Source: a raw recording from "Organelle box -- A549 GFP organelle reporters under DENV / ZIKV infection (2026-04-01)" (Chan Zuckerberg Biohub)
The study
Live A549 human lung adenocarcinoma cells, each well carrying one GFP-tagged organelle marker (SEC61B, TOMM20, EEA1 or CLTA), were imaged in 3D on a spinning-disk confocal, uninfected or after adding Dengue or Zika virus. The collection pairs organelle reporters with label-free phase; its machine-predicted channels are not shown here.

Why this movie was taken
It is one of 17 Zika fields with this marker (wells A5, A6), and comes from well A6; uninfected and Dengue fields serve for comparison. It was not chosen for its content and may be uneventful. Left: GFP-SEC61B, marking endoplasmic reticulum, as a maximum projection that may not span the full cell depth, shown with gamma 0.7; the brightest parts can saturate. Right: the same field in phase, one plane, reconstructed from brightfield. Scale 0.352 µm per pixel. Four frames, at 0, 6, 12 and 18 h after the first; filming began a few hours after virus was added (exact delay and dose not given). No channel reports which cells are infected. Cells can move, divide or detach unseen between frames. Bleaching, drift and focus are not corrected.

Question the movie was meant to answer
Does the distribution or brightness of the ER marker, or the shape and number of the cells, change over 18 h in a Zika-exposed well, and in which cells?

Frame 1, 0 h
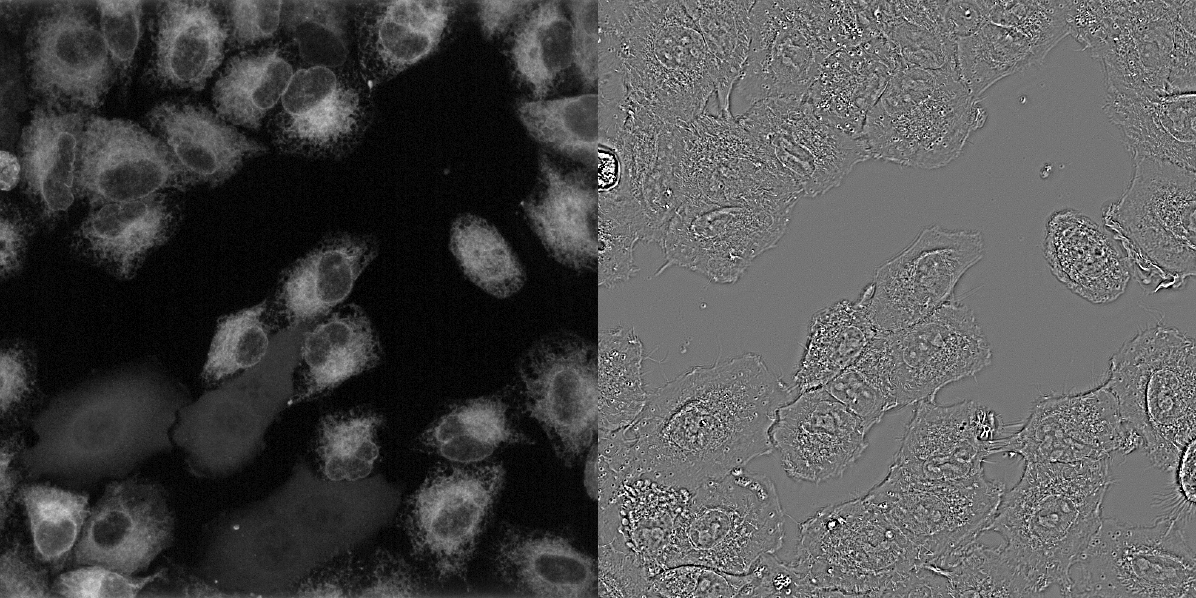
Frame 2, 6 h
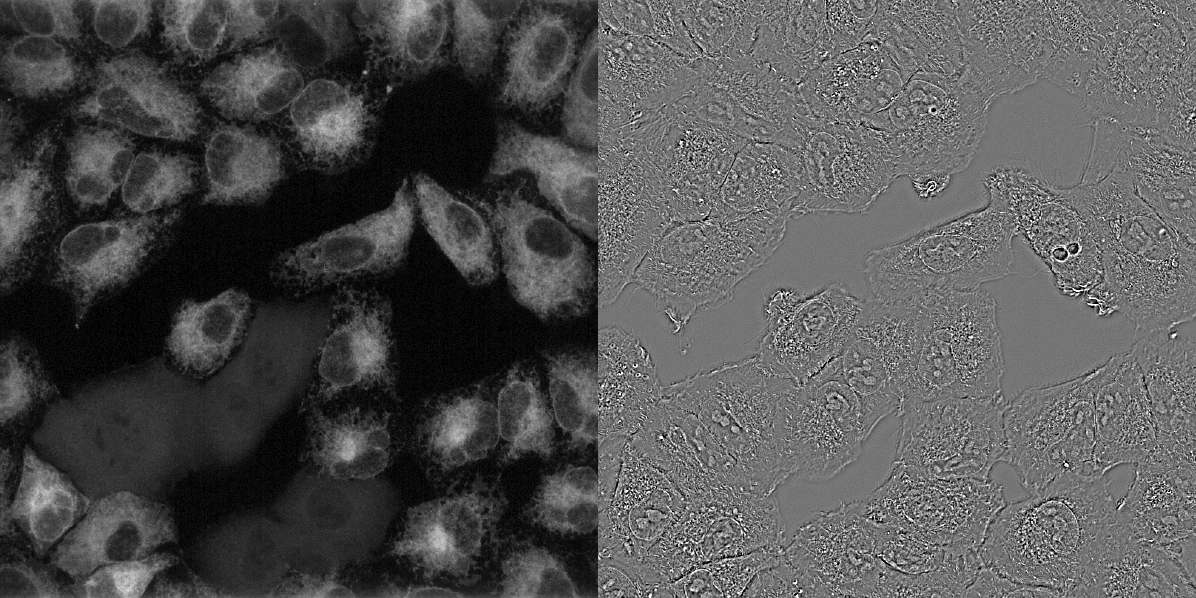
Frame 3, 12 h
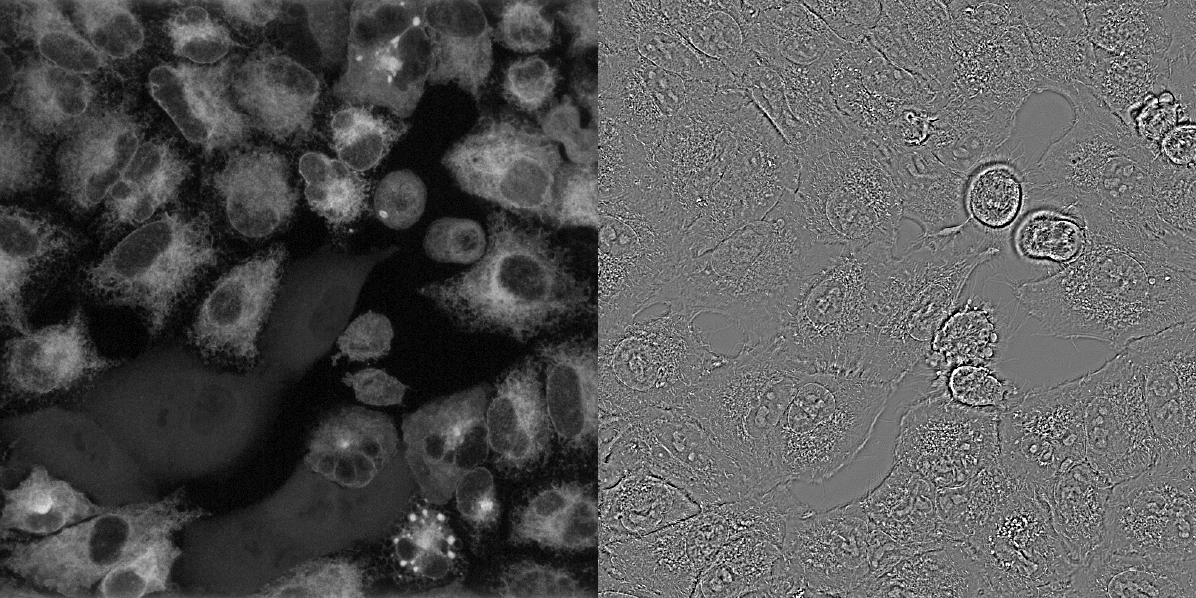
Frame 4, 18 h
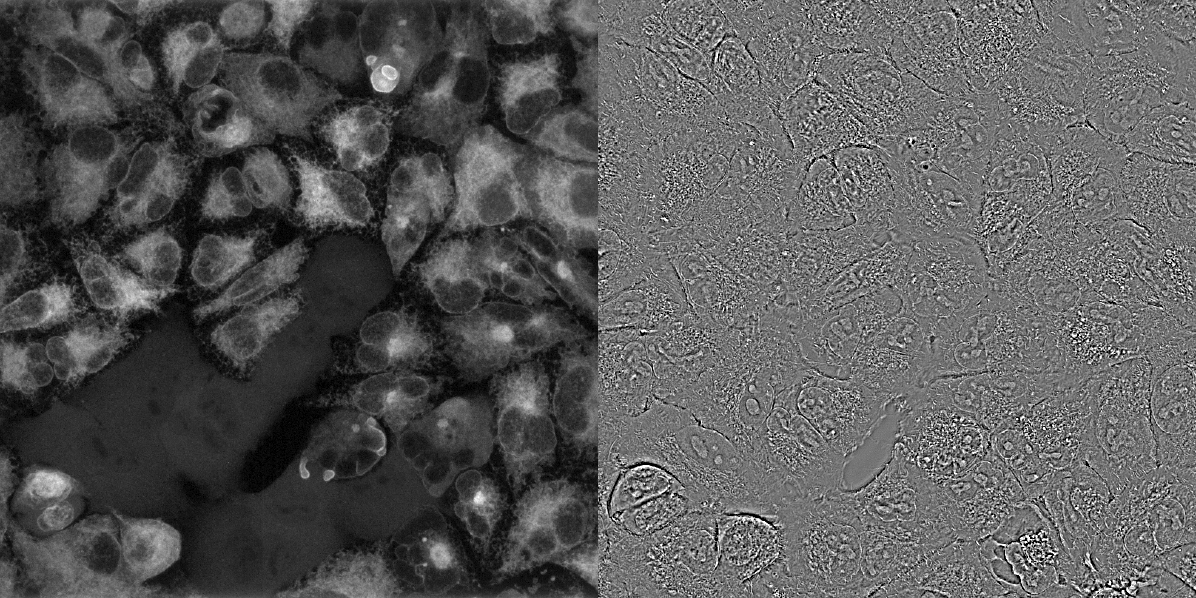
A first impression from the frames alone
SEC61B clumps give way to compact, sharply rimmed bodies in otherwise diffuse ER. At 12 h this cell has irregular bright SEC61B clumps over a smooth, network-free background. At 18 h probably the same cell holds a few rounded bodies with sharp bright rims, one apparently inside or over another, among the brightest structures in the field. Phase shows no matching rounded or collapsing cell. A simple juxtanuclear replication centre should be a filled, soft-edged mass. Smooth rimmed bodies instead suggest packed or whorled ER, membrane wrapped around a dilated lumen, or ER captured for degradation. The tagged, possibly overexpressed tail-anchored protein could promote stacking, so virus and reporter dose may act together. Earlier notes report similar bodies in another field of this well but not in the uninfected fields compared.

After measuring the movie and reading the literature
Bright-rimmed ER bodies appear late after Zika
In a Zika-exposed well, bright-edged, partly filled ER bodies 2-10 µm across were seen at 18 h in five cell-sized clusters across both fields opened, and in none of three uninfected fields; whether the virus causes them, and what they are inside, is untested.

First, what could not be tested: no channel marks infected cells, there is no z-stack, the listed fields of the second Zika well lack GFP, and nothing was filmed between 12 and 18 h. Cause and internal structure are therefore inferred.

The observation itself holds. At 12 h, the cell at the upper edge has smooth ER with irregular bright clumps. At 18 h, probably the same cell contains a large SEC61B body of about 10 µm, an oval with a crisp rim inside or over it, and a small ring nearby. Saturation and gamma do not explain the rims. The reader's phase statement needs correction: there is no rounded cell, but faint outlines follow parts of the bodies.

It repeats in the other field of the same well, where several cells have rimmed ovals along their edges at 18 h, and in another main-field cell. In a shuffled gallery, eight overlapping patches, five distinct clusters, were scored rimmed: all Zika at 18 h, none from three uninfected fields. Dengue gave solid beads at 12 h and one doubtful body. Scoring was only partly blind, and a plain count of sharp bright patches failed to separate conditions. All of this is one Zika well.

Structure is undecided. Of 22 bodies, 19 have a rim more than 10% above centre by a measure biased towards finding rims; the median is 1.22, and the largest body gives 0.97. A simulated 10 µm thin shell would give 1.7 or more, which one of 22 reaches. They are rimmed and partly filled, not demonstrably hollow, and a maximum projection could itself fill or superpose them. Two large main bodies have rims three to four times brighter than the envelope-like signal of their cell, suggesting stacked membrane, but in the second field the excess is only about 1.1-1.6 times. Several smooth 12 h cells have no bodies at 18 h, and the diffuse signal in the main cell did not fall, so an obligatory conversion of clumps into bodies is not shown.

The nearest paper opened describes drug-induced ER whorls of similar shape, size and number, labelled by GFP-Sec61β. ER-derived vacuoles are already described for Zika, and the central clump fits known replication compartments. What is left as new is the appearance of such rimmed bodies, live, in a Zika-exposed A549 well.

I commit to compact ER-derived bodies (about 75%), with whorls and dense-walled vacuoles about equally likely, and a virus link at about 65%.

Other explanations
1. ER-derived vacuoles of Zika paraptosis-like death (about 35-38%, the second half of the explanation above). For: reported for Zika (review), late, large. Against: interiors bright, no obvious clear vacuoles in phase.
2. ER-filled plasma-membrane blebs (about 8%). For: peripheral. Against: no high-contrast blebs in phase; one plane cannot exclude them.
3. Engulfed or overlying debris (about 8%). For: no z-stack; rounded cells nearby at 12 h. Against: several bodies per cell along the edge, weak phase contrast.
4. Simple replication compartment (about 4%). It better fits the central clump, which persists beside the bodies at 18 h.
5. Reporter-driven organised smooth ER alone (about 4%). Against: brighter-reporter cells in uninfected unin2_3 showed none. Reporter acting with virus is not excluded.
6. Projection, gamma, saturation or focus artefact (about 1%). Only 2-3 saturated pixels; gamma is monotonic and cannot make a rim. A maximum projection can superpose bodies at different depths, so 'one inside another' and 'inside the cell' are unproven, and it can fill or flatten interiors, so rim/centre is weak evidence on structure. It would not by itself make closed ovals only in this well.

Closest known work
Nearest opened: PMC8026990 (passages), thapsigargin-induced ER whorls. Same: GFP-Sec61β oval rings up to 5 µm (10 µm in the discussion), about 3 per cell, emerging from condensed GFP-Sec61β; without PERK, ER swells into large spheres; Sec61β overexpression did not enhance whorls. Differs: drug stress, NRK cells, EM proof, no flavivirus; it mentions whorls in herpes simplex-infected cells. Left as new: only the live appearance of similar rimmed bodies at 18 h of filming in a Zika-exposed A549 well.
PMC6971992 (opened, passages): review citing Monel 2017 on ER-derived vacuoles in Zika paraptosis-like death; original not opened.
PMC10754076 (opened, passages): live Zika ER clusters converging into perinuclear compartments, sparser ER; no rimmed ovals in passages read.
PMC7708840 (opened, passages): Sec61β-GFP with Zika, fixed at 48 h, perinuclear crescent; no rimmed ovals in passages read.
PMC9640912 (opened, passages): live ER reporter in Dengue; passages returned do not show such bodies.
PMC2737311 (abstract only): calnexin-induced organised smooth ER, not explained by GFP dimerization.

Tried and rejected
Count against specificity: sharp-edged bright patches did not separate conditions (18 h: 18 and 18 Zika, 37 Dengue, 4, 3 and 37 uninfected).
Replacement: 144 top-ranked patches, shuffled, labels hidden (72 from 3 uninfected fields, 48 from 2 Zika, 24 from 1 Dengue, all four frames). Eight were scored rimmed, all Zika at 18 h, but they overlap and are 5 distinct clusters. Eight solid-bead patches are about 2 cells (main and Dengue, 12 h). Three doubtful Dengue patches surround one body. One observer who had already seen the movies scored them; scores were noted, not written out before unmasking, so blinding was partial. At 18 h alone: 12 Zika, 18 uninfected, 6 Dengue patches. Uninfected fields were seen whole and as patches, not in the large crops given to Zika and Dengue.
Main-field cell with solid beads at 12 h did not show large rimmed ovals at 18 h, so beads were not shown to be precursors.
A check printed nothing and is not used. A check's mask merges bodies. Envelope values are approximate. The last search was refused.

